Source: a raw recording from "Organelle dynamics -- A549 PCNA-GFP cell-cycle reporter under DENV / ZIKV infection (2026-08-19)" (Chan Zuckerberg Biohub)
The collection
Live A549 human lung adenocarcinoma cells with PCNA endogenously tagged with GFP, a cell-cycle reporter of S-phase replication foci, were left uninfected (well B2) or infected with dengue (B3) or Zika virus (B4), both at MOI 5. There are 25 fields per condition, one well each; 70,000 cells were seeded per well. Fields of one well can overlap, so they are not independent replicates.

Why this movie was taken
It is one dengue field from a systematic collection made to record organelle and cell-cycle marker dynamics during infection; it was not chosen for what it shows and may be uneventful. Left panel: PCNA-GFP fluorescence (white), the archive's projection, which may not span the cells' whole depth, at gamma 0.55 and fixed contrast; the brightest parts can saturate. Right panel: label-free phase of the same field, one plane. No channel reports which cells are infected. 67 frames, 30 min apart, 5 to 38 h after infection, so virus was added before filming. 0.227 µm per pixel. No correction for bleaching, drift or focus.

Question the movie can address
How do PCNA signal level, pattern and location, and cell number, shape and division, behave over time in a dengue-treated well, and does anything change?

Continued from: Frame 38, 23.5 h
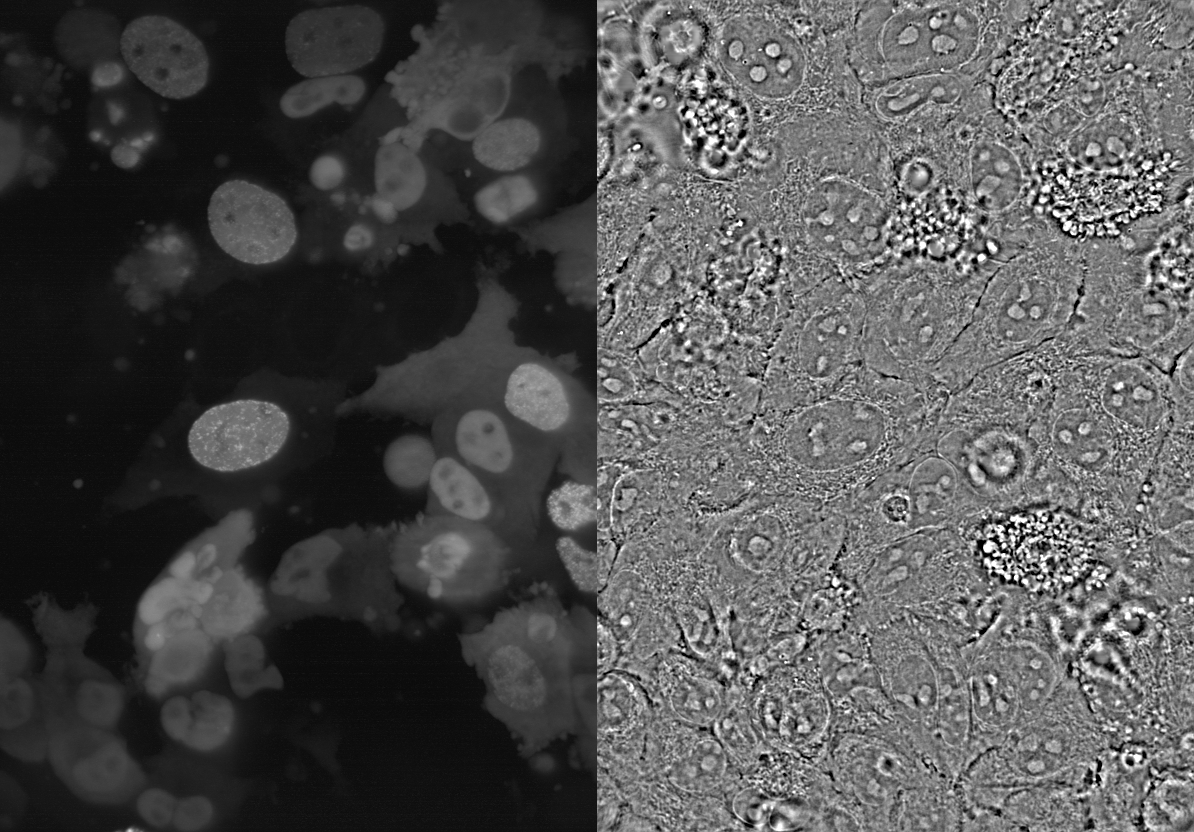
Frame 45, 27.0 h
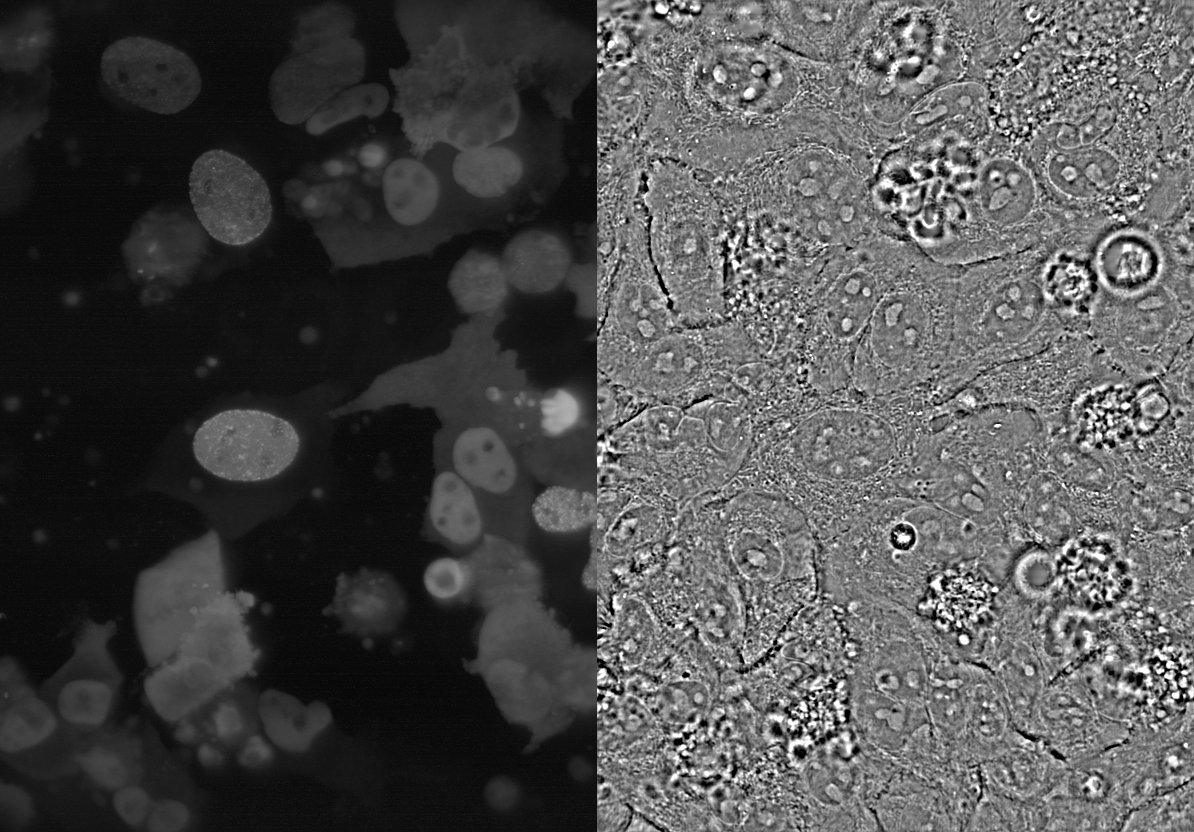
Cell death continues and now dominates this field, reaching cells in different cycle states. The bright right-hand nucleus keeps faint PCNA spots at 24.5 h, then condenses by 26.0 h into an intensely fluorescent, lobed mass shedding fragments, as expected of apoptotic pyknosis. A smooth nucleus in the lower centre shrinks and its cell blebs by 26.0 h, leaving a dim rounded remnant. A lower-left cell also collapses into PCNA-bearing globules.

The lobed nucleus, smooth since about 23.0 h, loses every outline between 26.5 and 27.0 h as PCNA fills its still-spread cell evenly. That matches envelope breakdown at mitotic entry after about 4 h of G2, although a ruptured envelope is possible. The lower-right nucleus instead fades slowly into its PCNA-filled cytoplasm, as expected of leakage or failing import.

The surviving upper central nucleus, nearly smooth since 19.0 h, abruptly regains fine foci at 26.0-26.5 h without dividing, so its clamps are reloading for resumed replication or repair. The central nucleus keeps sparse spots and the right-edge nuclei fading foci, while two adjacent smooth nuclei remain undivided.

Uninfected fields of this collection show no comparable wave of death, which favours infection over phototoxicity.

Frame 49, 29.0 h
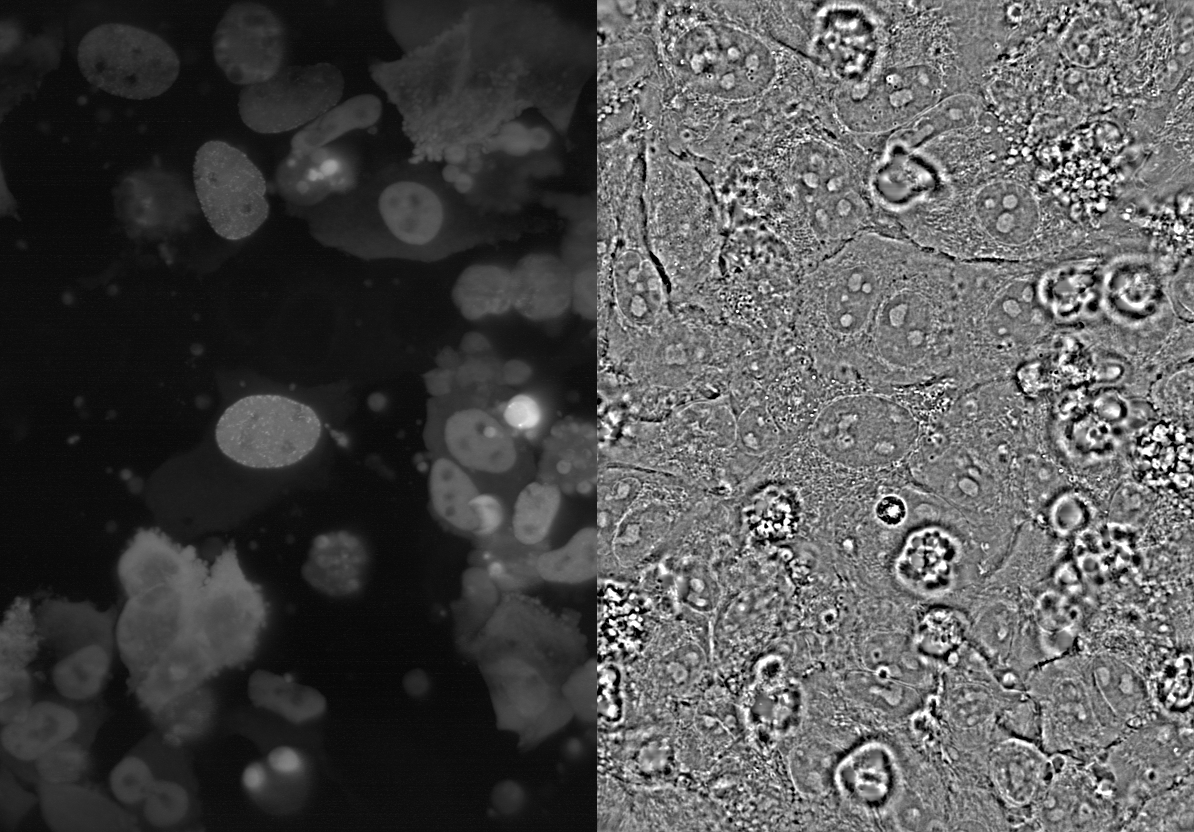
A cell divides amid continuing death. The lobed cell whose nuclear outlines vanished at 27.0 h rounds by 27.5 h and is two PCNA-filled bodies by 28.0-28.5 h, which confirms mitosis. By 29.0 h these spread beside the cells from the 22.5-23.0 h division, and nuclear outlines reappear dimmer than the cytoplasm. Their envelopes have evidently re-formed, but PCNA has not returned, and the older daughters still lack it after 6 h, so post-mitotic import appears to be failing.

The spread, PCNA-filled cell above the two adjacent smooth nuclei withdraws its long process by 27.5 h and blebs vigorously, then separates into rounded bodies by 29.0 h. At the upper right, a smooth nucleus narrows at 28.5 h and is lost among blebs by 29.0 h. Cells without detectable PCNA-GFP also collapse, near 27.5-28.0 and 28.5 h, so death is not confined to those with visible reporter.

The right-edge nucleus loses its remaining foci by 28.5 h without coarse clusters and becomes creased and narrower, more like deterioration than completed replication. The upper central nucleus indents while its regained foci fade to spots, and the bright central one keeps sparse spots. Dengue remains plausible but unproven.

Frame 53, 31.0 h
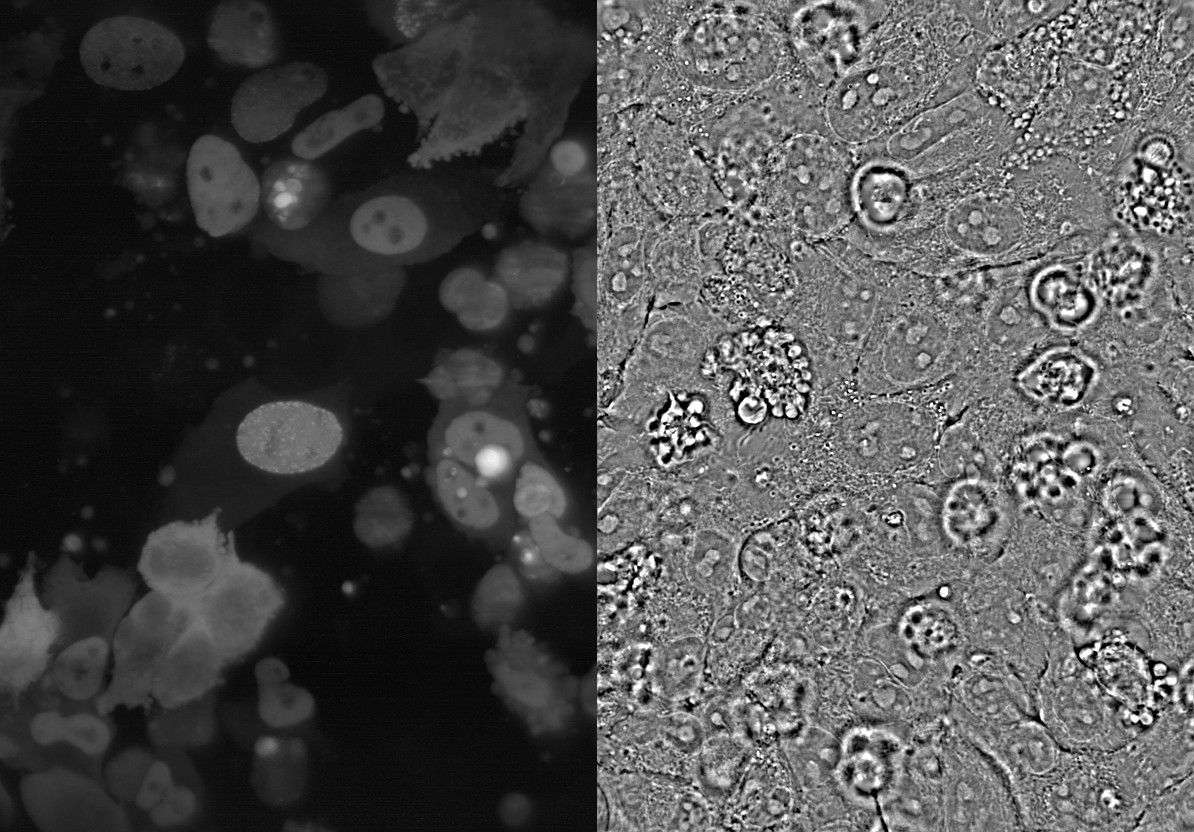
Death continues while replication in the survivors fails to progress. The PCNA-filled cell at the lower right steadily withdraws from its surroundings, becoming a small, blebbed body by 31.0 h, while a cell at the left edge also contracts and its PCNA signal intensifies. Left of centre, cells without detectable PCNA-GFP bleb vigorously, one in under 30 min before 31.0 h.

The upper central nucleus loses its remaining spots between 29.0 and 29.5 h, then stays smooth and intact with clear nucleoli. Having released most of its clamps at 19.0 h and reloaded some at 26.0 h, it may have finished delayed replication or repair, or abandoned it; its indentation did not foretell rapid collapse. The bright central nucleus keeps sparse rim and interior spots, which do not prove active synthesis.

In the lower-left cells that divided at 22.5-23.0 and 27.0-28.5 h, several dim nuclear compartments stand out by 30.0 h against cytoplasm about 1.3-1.7 times brighter. The lobed parent has thus passed on multilobed or fragmented nuclei, and PCNA remains excluded from them. Bright globules shifting over the adjacent smooth nuclei are probably drifting apoptotic debris, not new condensation. No new PCNA-positive division is evident.

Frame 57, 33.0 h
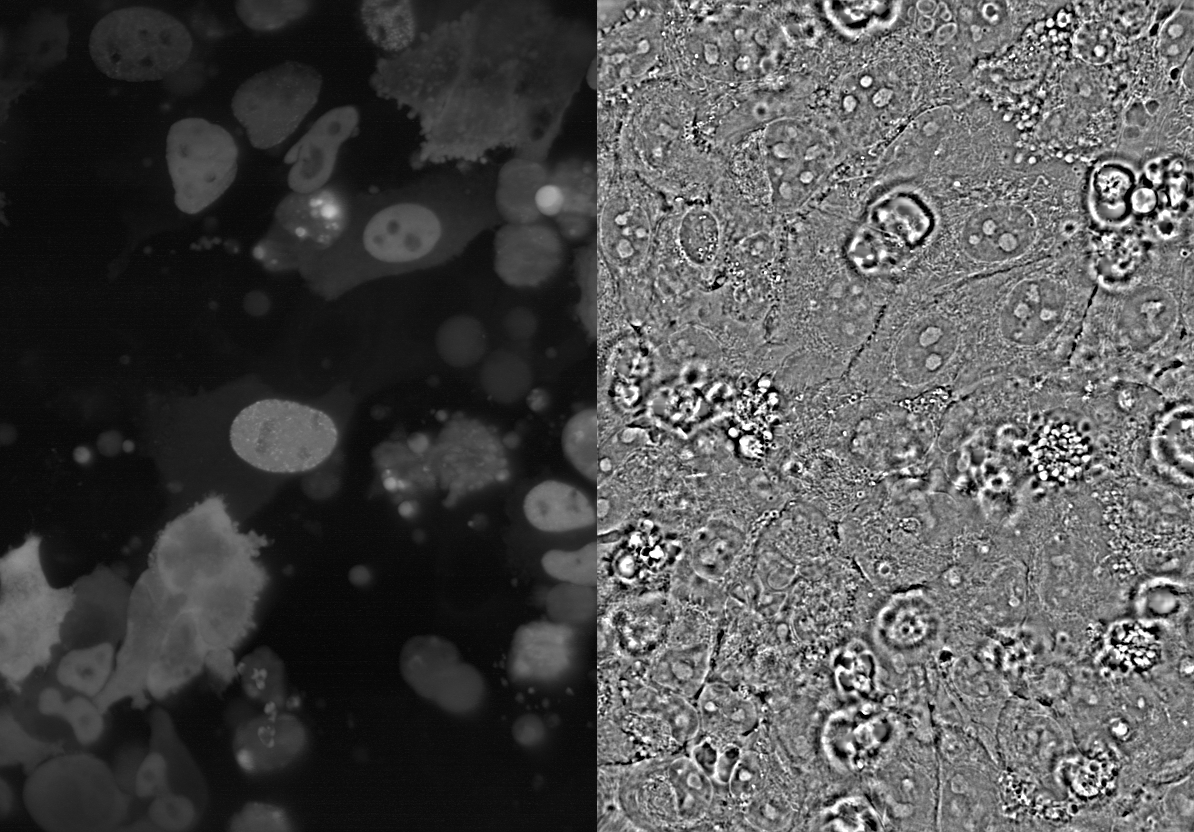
Apoptosis-like collapse now claims the two adjacent smooth nuclei that had stayed undivided. At 31.0 h both are intact within one PCNA-containing cytoplasm; by 31.5 h they are narrowed and pressed together, and by 32.0 h a blebbed mass replaces them, becoming compact by 32.5-33.0 h. Their joint failure within an hour suggests one binucleate cell, though sisters dying together remain possible. A lower-central nucleus is smooth at 31.5 h and fragmented by 32.0-32.5 h, while the lower-left sheet of PCNA-filled daughters retracts into a spiky, narrower form with nuclei still dim.

Survivors differ. The bright central nucleus keeps only sparse fine and rim spots, a remnant of the foci it mostly lost at 21.5 h, and still forms no large late-S clusters, consistent with stalled rather than slow replication. A folded right-hand nucleus regains a smooth outline with clear nucleoli by 32.0 h, so creasing alone does not predict death.

No PCNA-positive division is evident; the blurred two-lobed bodies are probably loose dying cells. Dengue remains a plausible, unproven cause.

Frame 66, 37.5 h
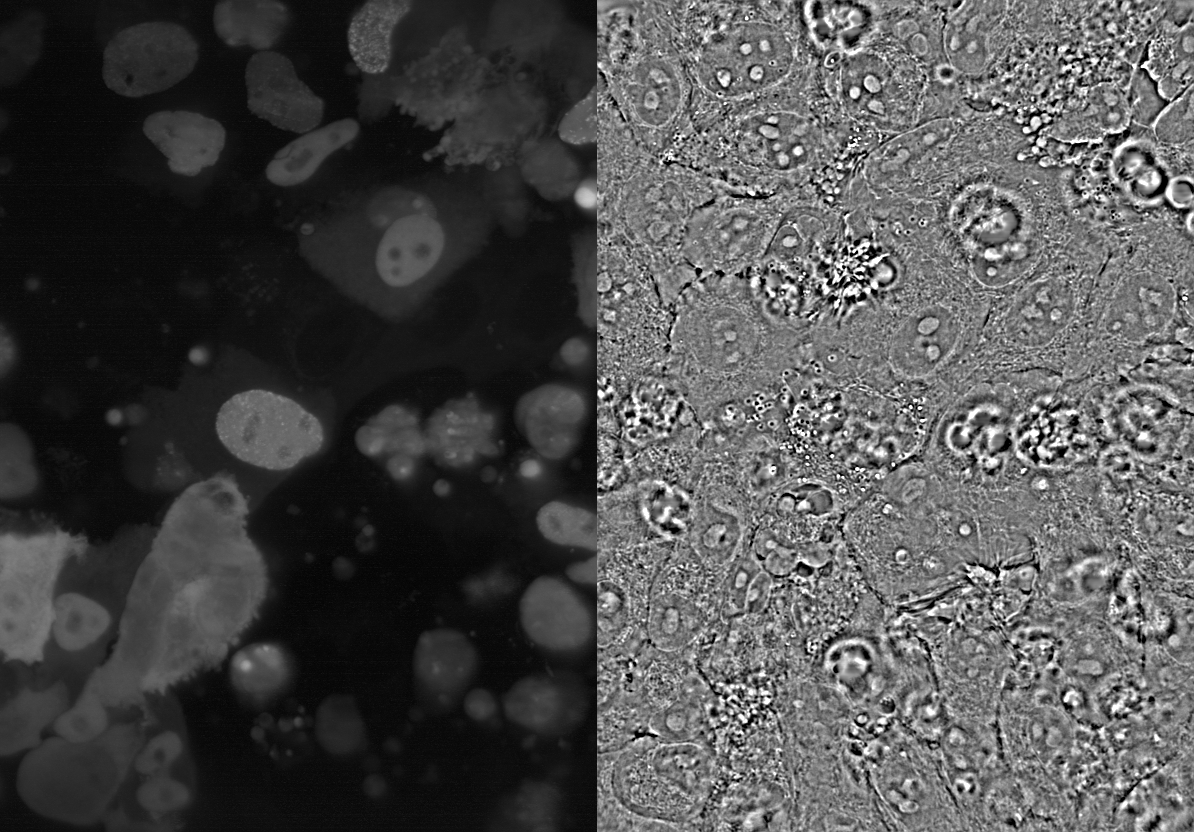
Death continues in this interval, now mainly in cells without detectable PCNA-GFP, while most spread PCNA-positive cells persist without visibly dividing. Left of centre, one such cell is blebbing by 36.0 h. Two more sites, flat at 36.0 h, hold spiky or granular masses by 37.0 h, probably fresh collapses, though drifting corpses could contribute.

The bright central nucleus still carries sparse fine and rim spots, 29 h after it loaded PCNA at 8.5 h and 16 h after most foci vanished without a late-S stage. Uninfected cells here complete S phase in about 8-16 h, so this nucleus has probably stalled with some clamps still bound; it has neither divided nor died. A top nucleus keeps distinct foci. The smooth nucleus in the PCNA-containing cytoplasm stays intact as apoptotic globules pass over it, so cytoplasmic PCNA alone does not predict rapid death.

The lower-left sheet of PCNA-filled daughters narrows but has not fragmented, suggesting slow retraction. The upper central nucleus, smooth since 29.5 h, becomes indented again by 35.0 h yet persists. Dengue could explain this decline, but indirect effects on uninfected neighbours remain unresolved.

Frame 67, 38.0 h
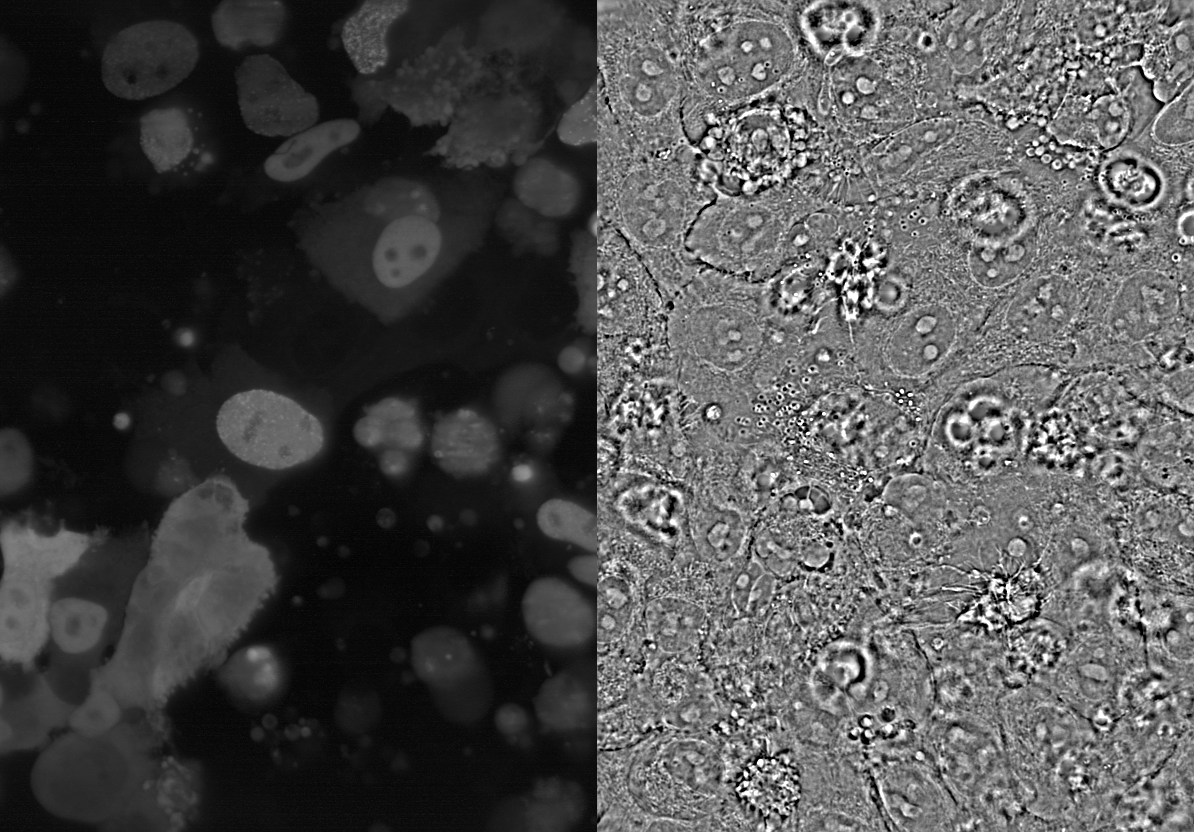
Apoptosis-like death reaches PCNA-positive cells again, and it is fast. The notched upper central nucleus, still smooth and spread at 37.5 h, shrinks within 30 min to a compact body shedding PCNA-bearing globules, while its cell becomes a ring of blebs. It is the survivor of the early pair, so both nuclei that released their clamps at 19.0-20.5 h have now died, about 15.5 h apart. At the lower left, the two-lobed nucleus beside the PCNA-filled sheet gives way to a granular mass, matched by a newly blebbed, spiky cell. A cell without detectable PCNA-GFP, right of the sheet, was already strung with retraction fibres and now pulls into a compact, spiky body.

The bright central nucleus keeps its sparse spots without large clusters, so replication there looks stalled. The smooth nucleus in PCNA-containing cytoplasm stays intact, and the sheet persists.

Over the movie, division gives way to scattered death, with the last PCNA-positive mitosis at 27.0-28.5 h. Uninfected fields stay intact, and one holds a mitotic cell at 38.0 h, so infection is the likelier cause. With one well per condition and no infection marker, it cannot be assigned to single cells.

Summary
PCNA clamps DNA polymerases to their template, so nuclear foci usually mark S phase and smooth nuclear signal marks G1 or G2. At 5 h these A549 cells form a near-confluent, unsynchronised sheet. Until about 18.5 h they cycle normally: nuclei load PCNA, gather it into large late-S clusters and clear it, sometimes within 30 min. Cells then release PCNA through the rounded body and divide, at 10.0-11.5, 12.5-13.0, 17-18, 20.5-21, 22.5-23 and, lastly, 27.0-28.5 h.

From 19.0 to about 22.5 h, seven nuclei that had been replicating for roughly 6-13 h lose most of their foci without late-S clusters, many keeping sparse spots. Apoptosis-like death is clear by 18.5-19.0 h, accelerates over 22.0-23.5 h and continues to 38 h, taking cells with smooth PCNA, with foci and without detectable reporter. Several late daughters never regain nuclear PCNA.

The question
PCNA pattern, location and survival all change. Refractile, rounded or blebbed material rises from about 5% to 39% of the phase image; two other dengue fields reach 22% and 39%, while three uninfected fields stay at or below about 6% at the times sampled. All 27 S-phase exits tracked in uninfected fields passed through strong, coarse foci, from 6 to 35 h, and one uninfected field holds a mitotic cell at 38 h. This favours infection over phototoxicity, and the sparser dengue field argues against crowding alone. But each condition is one well, infection is unmarked, and the uninfected fields are less crowded. A uniform arrest is not supported, because the lobed cell and its neighbour complete S phase and divide. Uncorrected bleaching and debris carrying signal prevent reading dimming as PCNA loss.

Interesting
First, S phase seems to be interrupted. The bright central nucleus loads PCNA at 8.5 h, loses most foci at 21.5 h and keeps sparse spots to 38 h; the upper central one drops its foci at 19.0 h, reloads at 26.0 h, clears at 29.5 h and dies at 38.0 h. Uninfected S phases last about 8-16 h. Their different S-phase ages suggest a common stress, perhaps stalled forks, from which ATAD5 removes PCNA in other human cells [PMC6914801] (fairly sure of the pattern, unsure of cause). EdU pulses with γH2AX and viral envelope staining would test this.

Second, daughters of the 22.5-23 and 27.0-28.5 h divisions, and the upper-right ones of 20.5-21 h, keep PCNA in the cytoplasm around dimmer nuclei, while a lower-left pair born at 21 h refilled within 3.5 h. In Huh-7 cells dengue reduces Nup153, Nup98 and Nup62 by 24 h [PMC7354628], which could impair import. One daughter born at 13 h behaves similarly, so a dengue link is tentative. An import reporter and nucleoporin staining would help.

Third, two adjacent smooth nuclei in one PCNA-containing cytoplasm collapse together at 31.5-32.0 h, whereas the early pair replicated out of step and died 15.5 h apart. A shared cytoplasm may synchronise death (moderately sure they were binucleate). Membrane labelling and a caspase-3 reporter would test it.

